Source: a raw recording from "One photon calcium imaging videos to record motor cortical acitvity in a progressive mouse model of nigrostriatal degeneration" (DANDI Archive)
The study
The authors record calcium repeatedly, at several ages, in excitatory neurons of primary motor cortex (M1) of MitoPark mice, which gradually lose nigrostriatal dopamine neurons, and of control mice, during a reach-to-grasp task.

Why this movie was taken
It is one of many recordings in the collection, not chosen for its content. It shows MitoPark mouse ncb2067 at the 14-week age point, freely moving; no reach times are given. Virally delivered CaMKII-GCaMP6f brightens as calcium rises when a neuron fires. The field, listed as layer 5 corticospinal neurons, is seen from the side through an implanted prism lens with a head-mounted one-photon microscope. Left: fluorescence, including out-of-focus glow; any vessels look dark. Right: same field, local change from baseline (dF/F minus its 25 px blur, zeroed at each pixel's 25th percentile, -0.4% black to +5.2% white); active neurons appear as bright spots, but motion or width changes at vessel edges can also show. Recorded at 20 Hz, 7 raw frames averaged per frame (about 0.35 s); the excerpt is raw frames 5851-7047 of 25101, 0 to 59.45 s on the clip's clock. Averaging blurs faster events. No motion or bleaching correction; scale not recorded; view may be rotated or mirrored.

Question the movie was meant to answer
Which M1 neurons change their calcium signal, when and where in the field, in a MitoPark mouse at this age?

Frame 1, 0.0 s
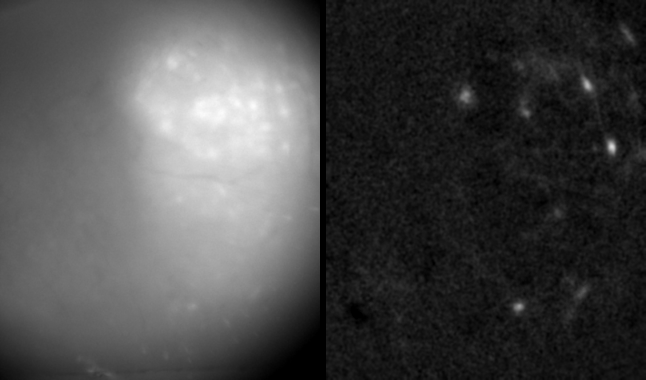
Layer 5 corticospinal neurons carry M1's output to the spinal cord, combining input from other cortical cells and the thalamus through dendrites that rise toward the cortical surface. When such a neuron fires, calcium enters through voltage-gated channels and GCaMP6f brightens, then fades over several hundred milliseconds, so each 0.35 s frame reports recent bursts rather than single spikes. In MitoPark mice, mitochondrial failure gradually kills midbrain dopamine neurons; other work places 14 weeks in the progressive phase. That loss should alter basal ganglia drive to M1 through the thalamus, as well as M1's own dopamine supply. The recording asks which cells still fire, and when.

Activity is sparse now. Two compact, elongated cells near one edge of the labelled cluster hold the highest calcium, and a faint thin process runs between them, probably a dendrite of one of them lying in the prism's side-on plane. A rounder, softer cell on the opposite flank and a weaker one between are also active, as is an isolated cell far below the thin dark vessel, near a dim streak that may be a neurite. Most of the densely labelled cluster is bright in raw fluorescence yet near baseline, so brightness there reflects expression and out-of-focus glow more than firing. Without reach times, none of this can be tied to movement.

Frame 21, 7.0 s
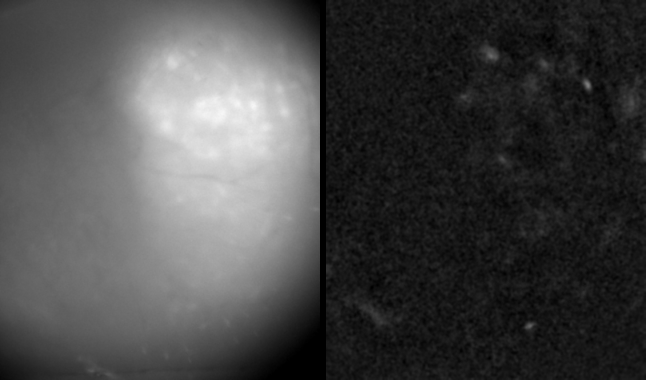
The active set has turned over rather than the whole population rising or falling, so these neurons appear to fire at separate times. The two elongated cells have come apart. The one nearer the vessel dims within about 2.4 s and is nearly silent by 3.5 s, while its partner stays bright through 5.6 s and only then weakens. A flat signal lasting that long is not the fall after one burst, so the partner probably kept firing. The process between them was clearest while the first cell was brightest, so it may be that cell's dendrite. A different faint process extends from the partner's far end at 3.5-5.9 s.

An upper cell beside the partner flares at about 5.2 s, the strongest new event here, and fades by 7.0 s. The rounder flank cell peaks near 1.0 s and declines over several seconds, either because its firing tapers or because it clears a large calcium load slowly. Two cells below the vessel are briefly active together around 3.5-4.5 s, which could reflect shared input or chance. By 7.0 s activity is weaker overall, though a new cell has brightened at the cluster's top and a small cell beside the now-silent isolated one remains active.

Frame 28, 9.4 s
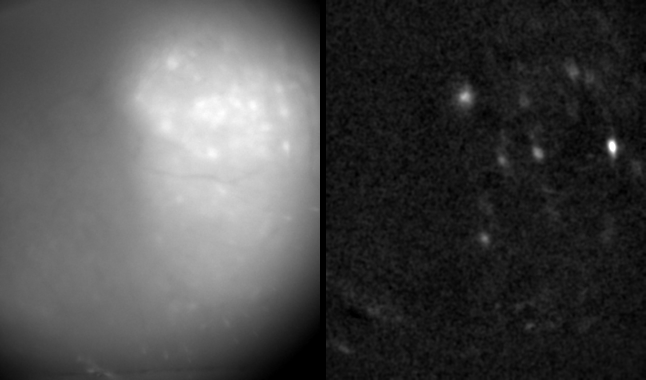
Firing revives after the lull, led by two neurons that were already active at the start, so the same cells are being recruited again. The vessel-side member of the opening elongated pair starts to brighten by 7.7 s and climbs until 9.4 s, when it also stands out in raw fluorescence. GCaMP6f rises much faster than that, so calcium is probably accumulating over repeated spikes or bursts. A small neighbour starts at about the same time but fades by 9.1 s, as expected after a shorter burst. They may share an input that one responds to for longer.

The round flank cell of the opening frames has brightened again by 8.4 s and stays high, while a cell beyond the vessel peaks around 8.7-9.1 s. Two cells near the cluster's vessel-side border join last. These staggered onsets argue against one synchronous volley, although a movement-related sequence cannot be tested without reach times.

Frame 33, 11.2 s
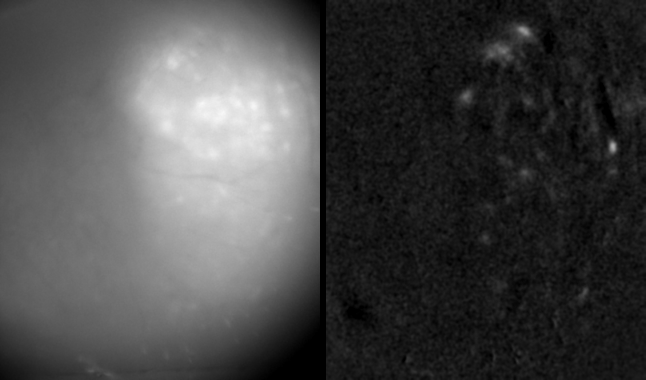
Firing widens briefly, then moves toward the cluster's top. A neighbouring pair near the upper edge brightens at 9.8 s and fades over the next second. A cell in the upper middle and another above it peak about 10.1 s, when roughly ten cells are above baseline. By 10.8 s a further cell at the very top has joined, and the signal beside it has spread into a soft patch, probably several close or out-of-focus neurons. Overlapping, staggered onsets suggest loosely shared drive, perhaps thalamic or cortical, rather than one volley.

The elongated edge cell declines after its peak yet remains visible at 11.2 s. It falls with a time constant of about 2 s, against about 0.5 s for the small neighbour that faded before it. Tapering firing would explain this, but so would slow clearance of a large calcium load. The round flank cell weakens similarly, and the two vessel-side border cells nearly fade out.

From 10.5 s a dark streak deepens beside the edge cell. The tissue shifts sideways slightly at 10.8-11.2 s and faint parallel streaks appear nearby, so movement explains the streak better than neuronal silencing.

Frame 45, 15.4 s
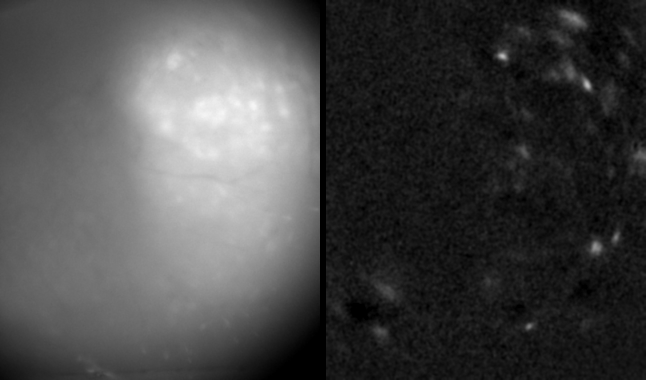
Firing falls to a lull, then restarts in a largely different set of neurons, now spread well beyond the dense cluster. The top group is fading at 11.9 s and gone by about 13.5 s. The elongated edge cell weakens while another cell, on its vessel side and not the small neighbour seen earlier, brightens to match it at 11.9 s; both then decline.

From about 12.6 s a large soft patch at the cluster's top builds. A compact cell on the upper flank brightens sharply by 13.3 s and is still active, though weaker, at 15.4 s, probably because it keeps firing. By 13.6 s the upper member of the opening elongated pair fires again and stays bright, without its old partner, so the two do not always fire together. Activity near the vessel is briefer.

Far beyond the vessel, a small cell is bright at 12.6 and 14.0 s but weaker between, suggesting separate bursts. A thin process shows at both peaks, probably a dendrite carrying calcium from backpropagating spikes. Two neighbours brighten at staggered times and are active together by 15.4 s.

The dark streak vanished by 11.9 s as the tissue moved back, supporting transient movement. A separate dark patch far beyond the vessel has lasted since about 9 s whatever the tissue position, so it is not motion; a site quieter than its usual level, or a slow vessel change, is more likely.

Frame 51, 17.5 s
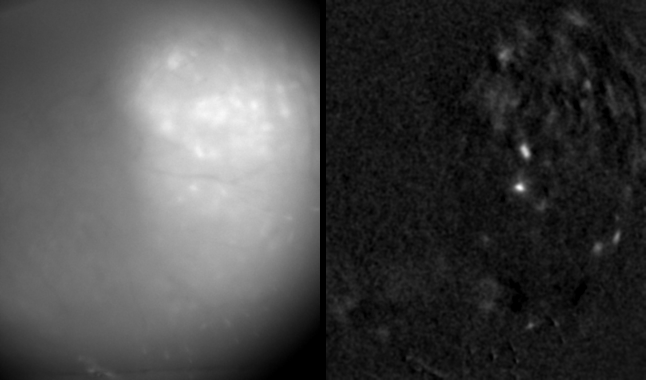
Firing first widens across the field, then concentrates in two neurons on either side of the thin vessel. Active sites roughly double between 15.4 and 16.1 s, in the upper cluster, along its edge and beyond the vessel, and then most fade, as if a shared input arrived and passed. The cluster-side neuron, already weakly active at 15.4 s, builds steadily. Its partner is near baseline at 15.7 s, appears by 16.1 s, and both peak around 16.8 s, bright enough to show in raw fluorescence. They probably fire repeated bursts under partly shared input, though chance overlap is possible.

As they brighten, thin processes extend from them toward the cluster's top and a shorter one leaves the far side of the partner. These are probably apical and basal dendrites carrying calcium from backpropagating spikes, which would place the brain surface toward the cluster's top.

Upper cells, including an edge cell that joins at 15.7 s, fade after 16.4 s. Beyond the vessel, the round cell declines while its elongated neighbour peaks near 16.4 s.

At 17.5 s the tissue has shifted sideways, so the late dimming and soft cluster glow are uncertain. The far dark patch outlasts its flanking spots, which peak near 16 s while the tissue is almost still, so those spots are probably neurons rather than motion.

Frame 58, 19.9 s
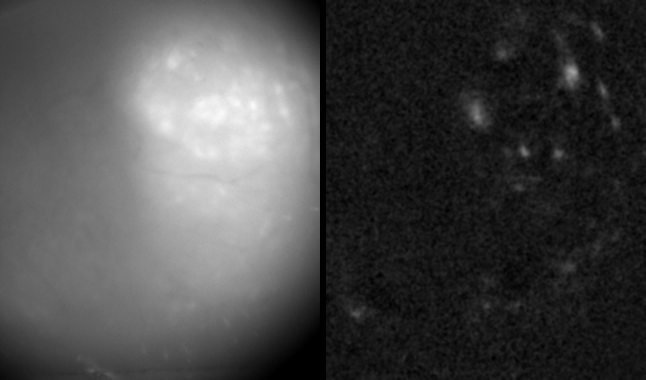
The paired neurons on either side of the vessel part company, and activity passes to new cells along the cluster's flanks. The partner beyond the vessel loses much of its signal by 18.2 s, probably because its bursts have ended. The cluster-side neuron fades about half as fast and is still visible at 19.9 s, so it probably keeps firing at a falling rate or clears its calcium more slowly. Any shared input therefore need not hold them together. The streaks are largely gone by 18.2 s while both cells keep dimming, which supports a real decline.

A small neighbour of the cluster-side neuron is active by 18.9 s, then weakens. An edge cell appears at about the same time with a process toward the cluster's top, and fades. On the opposite flank a soft cell, next to but not the same as the round one seen earlier, strengthens from 19.2 s, and an upper cell climbs steadily to 19.9 s, also trailing a process topward. These aligned processes strengthen the case for apical dendrites pointing toward the brain surface. Staggered onsets again suggest loosely shared drive.

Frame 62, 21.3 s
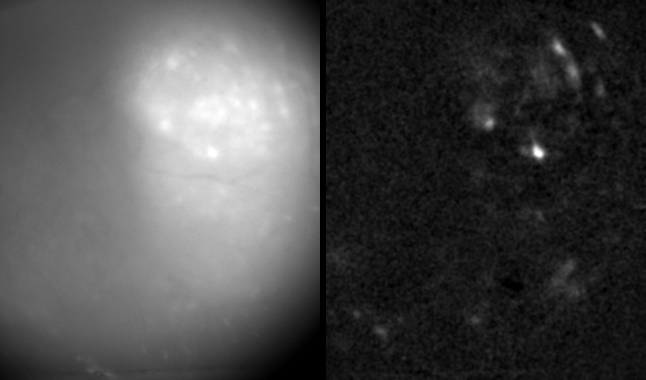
Activity narrows onto one strongly firing neuron at the cluster's vessel-side border. It is first evident at 20.3 s between two weakly active cells, then climbs through 21.3 s and stands out in raw fluorescence. A rise lasting about a second suggests calcium summing over repeated spikes. A thin process extends from it toward the cluster's top, probably an apical dendrite filled by backpropagating spikes. Its neighbours fade meanwhile, so closeness does not impose shared firing.

The soft flank cell now looks like two neurons: a compact one with its own topward process emerges by 20.6 s, and the broader, probably out-of-focus glow weakens around it.

The upper cell declines after 20.3 s while a spot along its topward process brightens, exceeding it by 21.3 s. Backpropagation takes milliseconds, so this delay favours a second neuron, and the process noted earlier may partly have been that cell.

The far dark patch has gone and its site is now brighter than usual. A different dark patch beyond the vessel has lasted since about 17 s through little tissue shift, so it too is more likely a quieter site or slow vessel change than motion.

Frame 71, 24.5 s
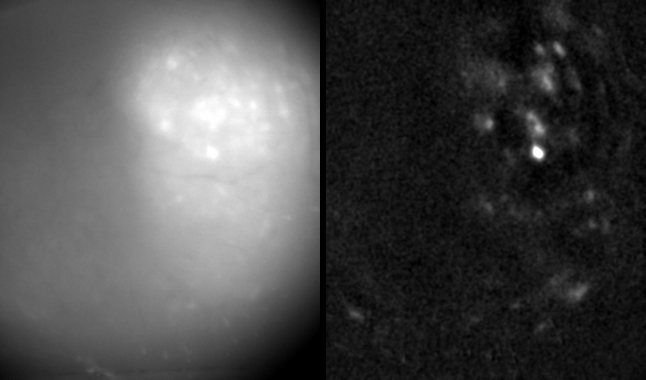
One border neuron keeps firing, in two waves, while activity around it widens again. Its calcium stays at the display ceiling throughout these 3 s, but its bright area peaks near 22.0 s, halves by 23.4 s and grows again by 24.5 s, so its spiking probably slackens and then picks up. A small neighbour is active from about 23.1 s, as the border neuron dips, and fades by 24.5 s, so any shared input drives them differently.

Spots on the border neuron's topward side emerge by 23.8 s and strengthen by 24.5 s. They were faint during the first wave, when the soma was just as bright, so they are more likely separate neurons than a dendrite newly filled by its spikes. An upper-middle group is active around 21.7 s, nearly silent by 23.1 s, then active again at 24.5 s, suggesting two bouts of drive. Of the adjacent upper cells, the lower fades while the higher remains, supporting two neurons.

Far beyond the vessel, a soft spot strengthens after the dark patch disappears by 23.1 s, so this one is probably a neuron.

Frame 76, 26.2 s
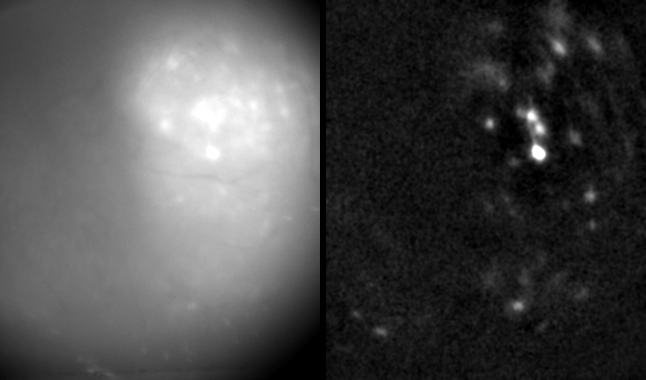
Firing strengthens in a row of cells at the vessel-side border while more cells join across the field. The border neuron stays at the display ceiling and its bright area grows by about two thirds, so its calcium is probably still rising under sustained spiking. Two spots on its topward side climb to about 26 s, while a third peaks around 25.2-25.5 s and then weakens. These different time courses strengthen the case for separate neurons with partly shared drive, though the faint bridge to the border neuron could be its apical dendrite or overlapping glow.

A small neighbour toward the vessel peaks at 25.5 s and fades, as after a short burst. The compact flank cell follows a similar course. The upper-middle group declines while the higher upper cell strengthens and an edge cell joins at 25.9 s.

Far beyond the vessel, the soft spot fades as the isolated cell active at the start brightens again. On the distant flank, activity passes from one cell to its neighbour, which peaks around 25.2-25.5 s.

Diffuse fluorescence has also risen across the cluster since about 21 s and peaks near 26 s. Many unresolved cells or neuropil may be active together, although blood volume or focus could contribute, so the drive now looks broader than a simple exchange between cells.

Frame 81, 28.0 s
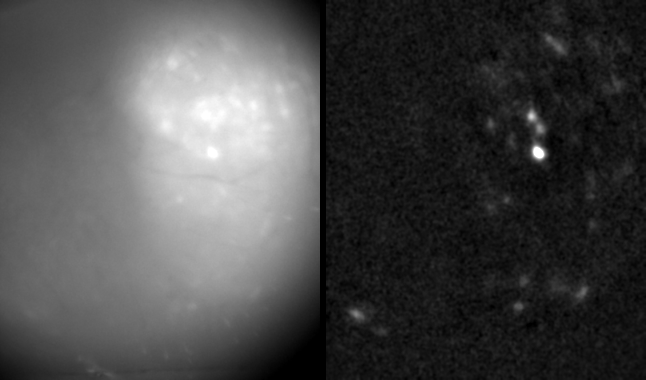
Firing in the cluster subsides, and the diffuse glow falls with it, while the border neuron persists. Its calcium is still at the display ceiling, but its bright area shrinks by about a third after 26.6 s, so it is already declining. The two topward spots fade slowly, and the compact flank cell and upper-middle group fade too, so shared drive to the cluster is probably falling.

At 26.9 s a beaded line extends from the upper spot toward the cluster's top, fading by 27.6 s. Its alignment and brief rise suggest calcium in an apical dendrite, though a row of small cells is possible. Because it continues the line of the two spots, the earlier case for separate neurons is weaker: one or both may be dendrite.

The higher upper cell dims into a streak whose topward end brightens as the rest falls. Opposite changes suit a second neuron there better than the first cell's dendrite. A curved streak at the distant edge, strongest at 26.9 s, is unexplained; it may be motion or a process. Far beyond the vessel, activity passes between two neighbours as the quieter one brightens through 28.0 s. A soft spot there strengthens again from 27.3 s, so the lull is not field-wide.

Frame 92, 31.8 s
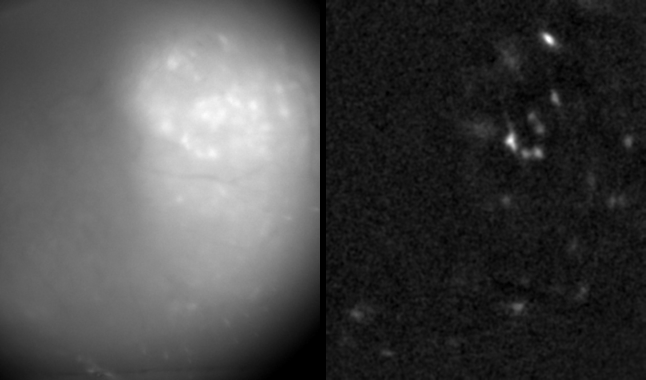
Firing passes from the long-active border neuron to a neighbour along the same border. The border neuron's calcium drops below the display ceiling by about 29.7-30.1 s and keeps falling, with a time constant near 2 s, so its spiking is tapering or has stopped and a large calcium load is clearing slowly. The neighbour appears by 29.0 s and peaks around 30.1-30.4 s. Its triangular soma and long process toward the cluster's top show classic pyramidal form. The process brightens with the soma and fades before it, as expected of a thin apical dendrite carrying calcium from backpropagating spikes, and strongly supports the brain surface lying that way.

The two topward spots outlast much of the border neuron's decline, and the lower recovers slightly by 30.4 s. That swings the case back toward separate neurons, though local dendritic calcium remains possible. A small cell between the two border neurons joins from 31.1 s. At the cluster's top, the topward end of the earlier streak sharpens into a compact cell by about 29 s and flares by 31.8 s, after the rest of the streak has gone, which confirms a separate neuron.

Far beyond the vessel, one cell fades as another flares near 30.1 s, then dims. Activity stays sparse and keeps changing hands.

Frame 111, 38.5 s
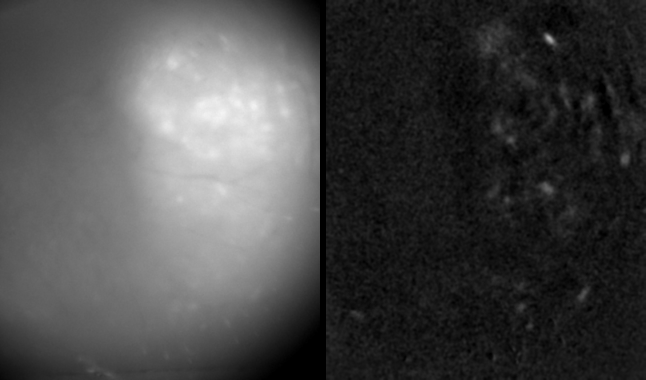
Firing revives briefly along the vessel-side border, then drains away until the cluster is nearly quiet. The triangular pyramidal neuron brightens again from 32.2 s and peaks at 32.5-32.9 s, and its apical process lights up with it, so it probably fires a second bout. The small cells linking it to the former border neuron form a faint arc. They may be a row of cells or a basal dendrite, but they fade by 35.0 s while the triangular soma remains, which favours separate cells. That soma then declines smoothly over several seconds, by tapering firing or slow calcium clearance, and a topward neighbour matches it at 37.4 s.

The compact cell at the cluster's top stays at the display ceiling through about 35.0 s and is still visible at 38.5 s, so its spiking probably lasted for seconds, independently of the border group. Far beyond the vessel, one cell peaks around 32.9-33.9 s. At 36.4 s the small cell that showed a process earlier flares again, and the same process runs from it toward a neighbour, probably its dendrite.

The tissue shifts one way at 37.1 s and back by 38.1 s, leaving streaks, but most of the decline came earlier. By 38.5 s a cell just beyond the vessel has brightened, also in raw fluorescence. It lies too far along the vessel to be the earlier pair's partner.

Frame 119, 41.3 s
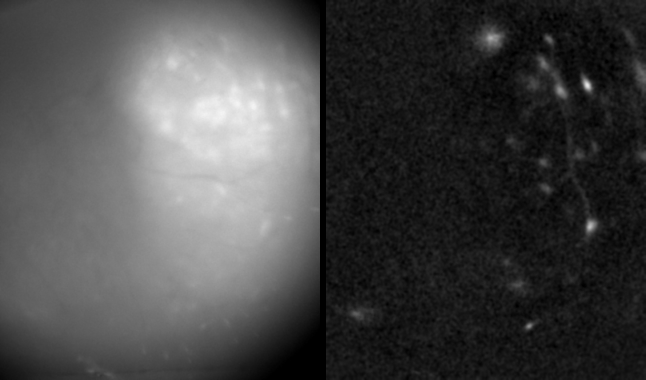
Firing revives after the lull, and one neuron beyond the vessel now shows much of its pyramidal form. Its soma appears faintly by 39.5 s and climbs through 41.3 s, while a thin process becomes traceable past the vessel and through the cluster toward its top. This is probably an apical dendrite carrying calcium from backpropagating spikes. It emerges after the soma because a thin process needs more calcium to be visible, not because spikes travel slowly. It seems to reach an elongated upper spot that was already active at 39.5 s, when the soma was weak, so that spot is more likely a separate overlapping neuron.

The cell just beyond the vessel peaks near 39.2 s and then fades, so neighbours again fire at different times. A soft patch at the cluster's top builds, probably out-of-focus neurons. The upper elongated cell of the opening pair, now compact, reappears at 39.9 s and flares at 41.3 s as the top cell weakens. Far beyond the vessel, the small cell and its process brighten around 39.9-40.2 s, then the process fades first. Motion streaks have largely cleared by 39.5 s, so these rises are probably neuronal.

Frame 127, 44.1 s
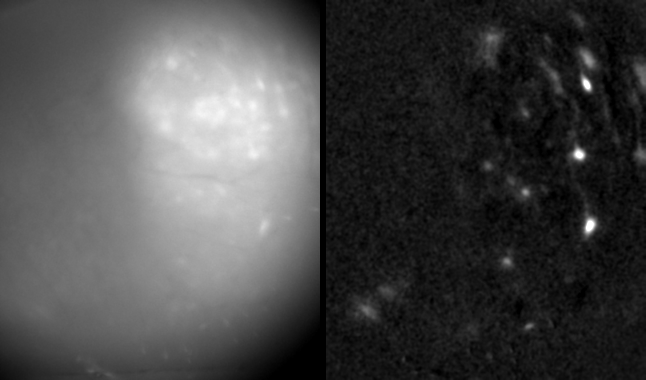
Three neurons now fire strongly and persistently, while weaker cells take turns around them. The pyramidal neuron beyond the vessel climbs to the display ceiling by about 42.7 s and stays there, so its spiking is probably sustained. Its apical process near the soma stays visible throughout, as expected if backpropagating spikes keep loading it with calcium.

The elongated upper spot weakens to a streak as that soma rises, which supports a separate neuron. The compact upper cell holds the ceiling from 41.6 s, and a topward neighbour joins from about 43.0 s.

A border neuron beside the process appears at 41.6 s, peaks at 42.0 s, dips near 43.0 s, then climbs to the ceiling by 43.8 s, suggesting two bouts. By 44.1 s a process runs topward from it, probably its own apical dendrite, overlapping the first neuron's path.

On the opposite flank, one cell peaks around 43.0-43.7 s before another brightens nearer the vessel. Streaks at 44.1 s indicate slight movement, so the smearing of the cluster's top patch is uncertain.

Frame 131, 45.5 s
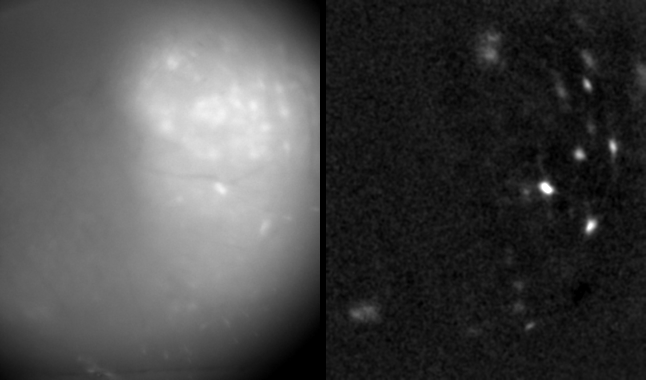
Strong firing is handed to a neuron just beyond the vessel while the three long-active cells begin to taper. This is the same cell that peaked near 39 s, so it is firing a second, stronger bout. It is weak at 44.4 s, climbs steeply and reaches the display ceiling by 45.5 s, bright enough to show in raw fluorescence. A rise of about a second suggests calcium summing over repeated spikes, and the short topward process visible by then is probably its apical dendrite. A small neighbour weakens meanwhile, so proximity again does not impose shared firing.

The border neuron dims steadily from 44.8 s and the compact upper cell follows, while the pyramidal soma beyond the vessel declines only slightly. Its apical process sinks into the background over this second, as expected if spiking slows and thin dendrites clear calcium first. The border neuron's topward process also goes as the motion streaks clear, so calling it a dendrite is now less secure.

The vessel-side cell of the opening edge pair fires again, appearing at 45.1 s and brightening quickly. The cluster's top patch outlasts the streaks and resolves into two spots, supporting neurons there.

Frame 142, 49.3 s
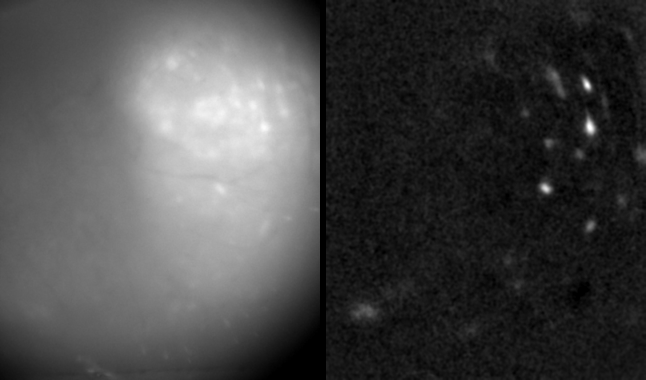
Firing widens briefly around 46 s, then moves back from the neuron just beyond the vessel to two cells in the upper cluster. At 45.8-46.5 s about a dozen sites are active, including the edge cell, an upper elongated spot, the cluster's top patch and cells far beyond the vessel. The overlap suggests a short shared drive that most cells do not follow for long.

The vessel neuron peaks around 46.2 s and then dims over about 3 s, so its spiking is tapering or its large calcium load is clearing slowly. Its short topward process is lost well before the soma, as expected if calcium clears faster from a thin apical dendrite. The pyramidal soma beyond the vessel and the border neuron also decline gradually, while the edge cell fades faster.

The compact upper cell dips at 46.2-46.9 s, then fires a second bout that peaks near 48.6 s. A neuron below it brightens at 46.2 s, weakens, and climbs again to near the display ceiling by 49.3 s, standing out in raw fluorescence. Its tapered, topward-pointing soma suggests the base of an apical dendrite. The two cells' late rises overlap, but their earlier changes ran in opposite directions, so any shared drive is intermittent.

The cluster's top patch fades after 46.2 s, and most activity far beyond the vessel also subsides.

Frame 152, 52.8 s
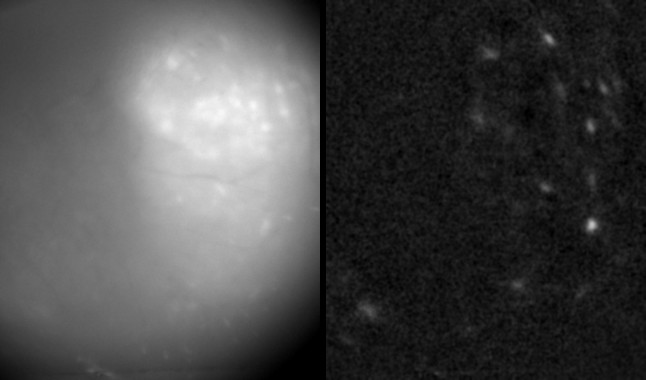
The strong firing in the upper cluster runs down, and the pyramidal neuron beyond the vessel becomes the most active cell. The compact upper cell fades almost to baseline by 52.1 s, while the tapered neuron below it dims more slowly. Both decline over seconds, so spiking probably tapers, or calcium clears, at different rates. The neuron just beyond the vessel holds its calcium through 50.4 s before weakening, so its earlier taper paused rather than ran straight to silence.

The pyramidal soma strengthens by 50.4 s, eases off, then jumps by 52.8 s, suggesting two bouts. A faint segment topward of it appears with the second rise, probably its apical dendrite, though a separate weak cell is possible.

A cell on the cluster's upper flank sharpens out of soft glow and peaks near 50.8 s, then fades. At the very top, the cell that was bright from about 29 to 40 s returns from silence around 52.1 s and brightens. Far beyond the vessel, one soft cell stays active throughout. Another appears there by 51.8 s and outlasts an adjacent dark patch, which favours a neuron over motion.

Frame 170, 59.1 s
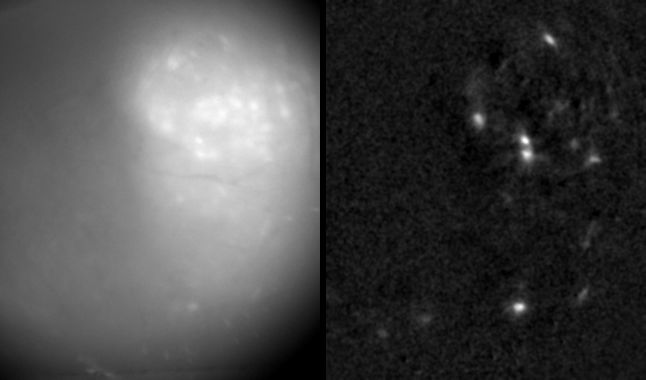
Firing leaves the pyramidal neuron beyond the vessel and ends the excerpt in a scattered set of cells, several of which have fired before. That neuron's calcium falls steadily after 52.8 s, and it is nearly lost by about 57.0 s as its second bout runs down.

On the cluster's flank, soft glow resolves into two touching neurons, at the same two sites that were active around 20-25 s. The inner one is stronger at 54.9 s, the outer one at 57.0 s, and only the outer remains at 59.1 s, so even adjacent cells probably follow partly separate drive.

Far beyond the vessel, the isolated cell of the opening frames emerges again by 53.9 s beside the soft one and outlasts it. It strengthens and stays bright from 56.0 s, suggesting sustained spiking. A cell just beyond the vessel is active only around 58.1 s.

Two aligned spots at the vessel-side border rise from about 58.5 s and flare by 59.1 s, also in raw fluorescence. They may be separate neurons or a soma and its proximal apical dendrite. An edge cell flares with them at 58.8 s, and the cell at the very top returns after near-silence, probably a second bout. Together these onsets could mark a shared input. Streaks at 59.1 s indicate some movement, but too little to explain these flares.

